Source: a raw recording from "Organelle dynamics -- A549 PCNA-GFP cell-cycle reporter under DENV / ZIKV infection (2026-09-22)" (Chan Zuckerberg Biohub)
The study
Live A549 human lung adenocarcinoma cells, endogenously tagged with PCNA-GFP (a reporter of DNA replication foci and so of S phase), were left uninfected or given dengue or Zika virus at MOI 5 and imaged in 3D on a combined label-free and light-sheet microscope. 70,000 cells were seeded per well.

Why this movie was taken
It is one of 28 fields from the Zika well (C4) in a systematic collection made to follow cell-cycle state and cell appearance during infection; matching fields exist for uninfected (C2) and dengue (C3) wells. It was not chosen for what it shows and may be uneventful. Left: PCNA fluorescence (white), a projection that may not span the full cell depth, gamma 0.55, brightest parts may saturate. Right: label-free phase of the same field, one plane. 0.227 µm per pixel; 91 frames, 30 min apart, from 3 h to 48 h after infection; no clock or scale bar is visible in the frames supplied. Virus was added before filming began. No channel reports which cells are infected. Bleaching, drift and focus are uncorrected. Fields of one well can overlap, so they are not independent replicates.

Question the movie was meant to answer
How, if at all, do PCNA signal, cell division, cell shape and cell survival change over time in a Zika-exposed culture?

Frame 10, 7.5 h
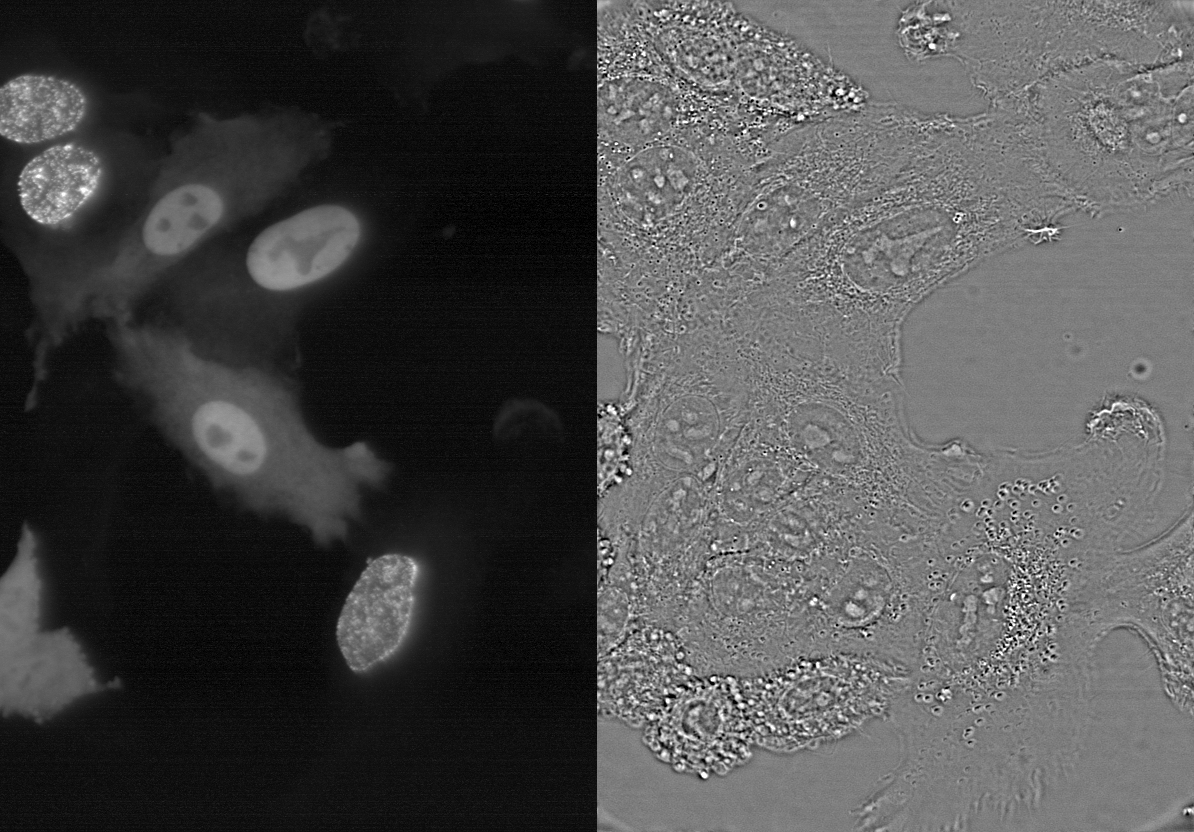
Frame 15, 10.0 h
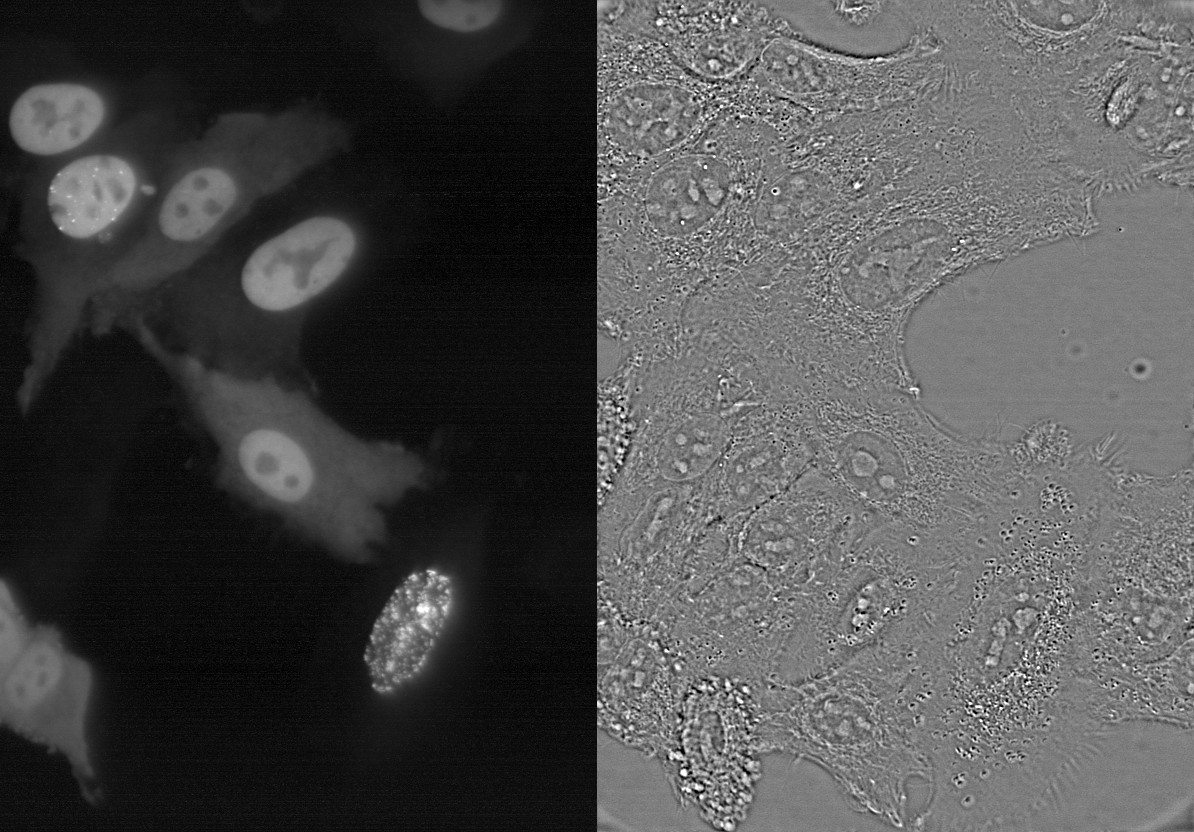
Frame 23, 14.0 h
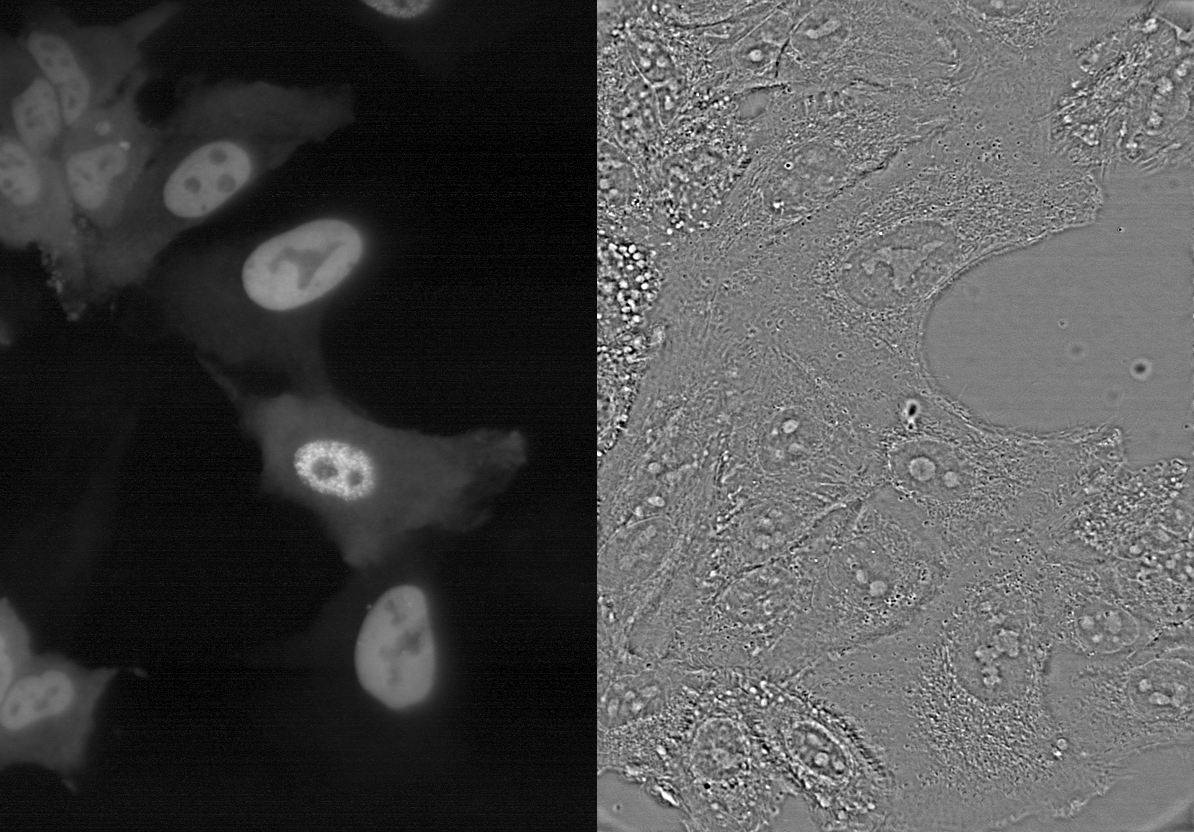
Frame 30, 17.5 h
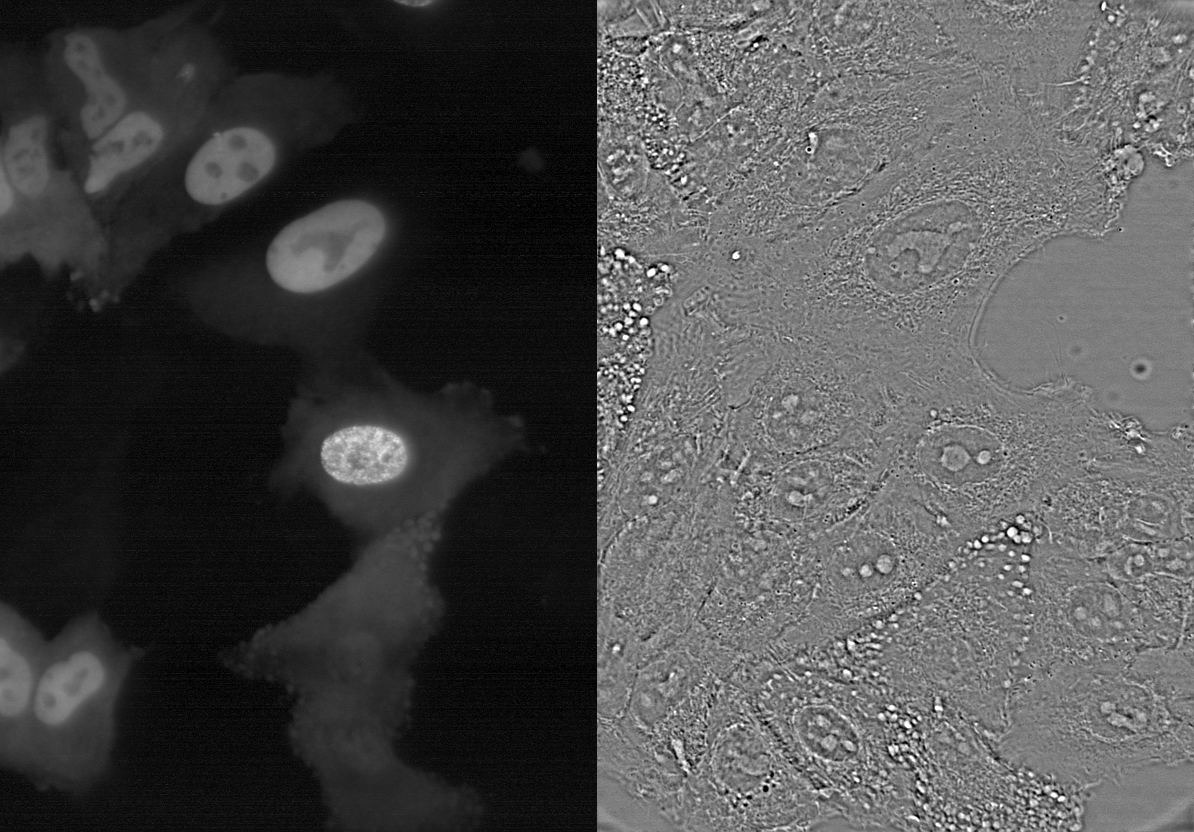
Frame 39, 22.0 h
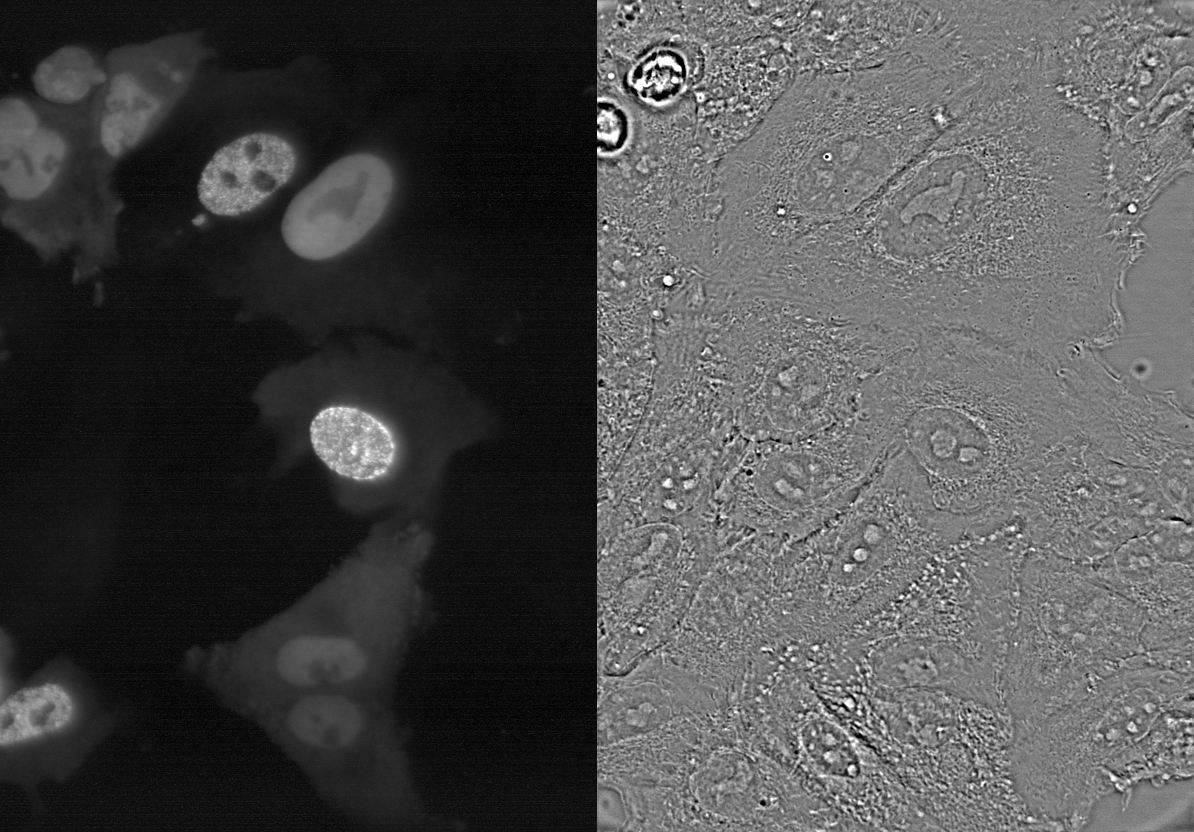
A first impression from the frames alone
Speed of PCNA re-import after mitosis may track the length of the following G1. Seen: the central daughters show PCNA-marked nuclei within about an hour of division and enter S about 6 h after birth. The 6.5 h daughters keep PCNA largely cytoplasmic for hours and enter S only after 12 to 13 h. The 16.5 h daughters also re-import slowly, keep dim nuclei and die after about 15 h without foci. Inference: early nuclear PCNA could report how committed a newborn cell already is to the next cycle, through licensing, CDK activity or import capacity. The 6.5 h pair is too early for much viral effect, so this may be ordinary A549 heterogeneity. A cell from the top-edge division at 25 h seems to re-form its nucleus fairly quickly yet never enters S, which is a partial counterexample.

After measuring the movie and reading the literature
Newborn cells' PCNA and wait before DNA copying
In three films of uninfected lung cancer cells, 9 of 12 newborn cells that did not start copying DNA within 10 hours had a weakly marked nucleus two hours after birth, against 0 of 11 that did start, but the pattern failed in virus-exposed cells and may only reflect how fast cells flatten.

The tests that would settle the cause could not be run: there are no volumes, no neutral import cargo and no p21 or CDK2 reporter. What follows is an association.

PCNA leaves the nucleus at mitosis and must return before a daughter can replicate. The first reader proposed that slow return foretells a long G1, from three pairs in one Zika field. Those pairs are largely as described: the central sisters recover within about half an hour to an hour and start foci at about 6.25 h; the 6.5 h pair takes about 2 h to show a nucleus and starts at 12 and 13 h; the 16.5 h pair recovers slowly and dies without foci. By the uniform ring measure, though, the central sisters are scarcely above the pair that died.

I therefore tracked 50 daughters of 25 divisions in six movies. In uninfected fields higher early N/C goes with earlier S: concordance 0.73 at 2 h and 0.76 at 3 h (mother-level p 0.055 and 0.023). Using a cut-off chosen afterwards, 0 of 11 cells that entered S within 10 h were below 2.25, against 9 of 12 that did not, the nine from five mothers. In infected fields it fails: 5 of 10 entrants and 9 of 13 non-entrants lie below.

High N/C does not ensure entry either. An uninfected pair among the fastest went about 42 h without foci, and a Zika pair 24-31 h. Conversely, dengue and Zika sisters with middling values entered at 4-4.5 h.

Time in culture is a confounder: late-born cells have lower N/C and longer waits, and linear adjustment leaves p 0.14. But a test against my own reading, restricted to births at similar times, kept concordance at 0.82 (p 0.034, 15 cells of 8 mothers) at 2 h; other windows, 3 h and stratified tests gave p 0.07-0.15 by ring. Time is not a full explanation.

The projection could produce much of it. Cytoplasm above and below the nucleus masks it until the cell thins. N/C follows cytoplasmic brightness (rho -0.87) far more than nuclear brightness (0.47) relative to birth, although this is partly arithmetic. Half-hour sampling adds jitter but cannot create a 1.5-2 h delay.

So the delay and an uninfected trend are seen; respreading is my preferred cause, untested; import speed as a report of commitment remains possible. A viral cause of slow return is unlikely, since uninfected pairs show it. The nearest opened work, PMC5464964, follows PCNA from mitosis to S and its decline in quiescence. The early ratio against later G1 length is what I did not find there. All uninfected cells come from one well, so replication is needed.

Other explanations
1. Inherited state of the mother (stress, p21, low CDK2) slows recovery and lengthens G1: about 20%. For: sisters usually resemble each other; the trend persists among births of similar time. Against: discordant sisters with near-equal N/C (dengue births at frames 27 and 39); no reporter, so untested.

2. Import or licensing itself sets or reports commitment: about 15%. For: 0 of 11 uninfected S entrants below 2.25; leaving out any one mother keeps C at 0.71-0.85. Against: 3 of 12 uninfected non-entrants above it; infected cells split 5 of 10; absolute nuclear PCNA does not predict (C 0.58).

3. Chance or method: about 8%. Small clustered sample, post hoc threshold, unblinded hand spots; disc score gives only p 0.072 and 0.042.

4. Viral effect as cause of slow return: about 2%. Slow pairs occur in uninfected fields (0213 frames 38 and 69; 0076 frame 56; 0137 frame 59). Whether infection abolishes the trend is open: single wells, cell deaths, infection of each cell unknown.

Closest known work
Nearest: PMC5464964 (passages opened), endogenous mRuby-PCNA live reporter. Same: PCNA is followed from mitosis to S in single cells, moves to the cytoplasm at envelope breakdown, stays low in the nucleus for 8-10 h, declines gradually in quiescence. Differs: in the passages read, early-G1 N/C is not set against later G1 length. That relation is what would be left as new.

PMC2882901 (passages opened): chromatin-bound Mcm6 and PCNA in fixed cells give two G1 states around the restriction point; no import kinetics.

PMC8703172 (passages opened): spontaneous quiescence of variable length and discordant sisters in 3T3/PC3; p27 reporter, no PCNA import.

PMC5608403 (passages opened): protein levels in CDK2-increasing and CDK2-low cells, e.g. Cdt1; no PCNA passage returned.

PMC5364389 (abstract only): mother S-phase damage and p21 arrest daughters in G1.

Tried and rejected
- Ring segmentation fails on touching sisters and faint nuclei (overlays). Clear failures flagged in checks were dropped and 15 daughters re-measured by hand, unblinded to fate. The ring-only results still contain some poor masks.
- Disc score: weaker in uninfected (C 0.71, 0.73), none in infected.
- Nuclear brightness alone: no prediction in uninfected cells (C 0.58, p 0.29).
- My earlier claim that birth time accounts for the trend: weakened by the restricted-window test, so narrowed.
- A check returned no output; rerun as 33.
- Top-edge division at 25 h seen (frames 45-53) but not scored: debris and edge. It has no foci by its death, as the first reader said.
- Zika fields 0061, 0035 and 0150 not opened (five-movie limit).

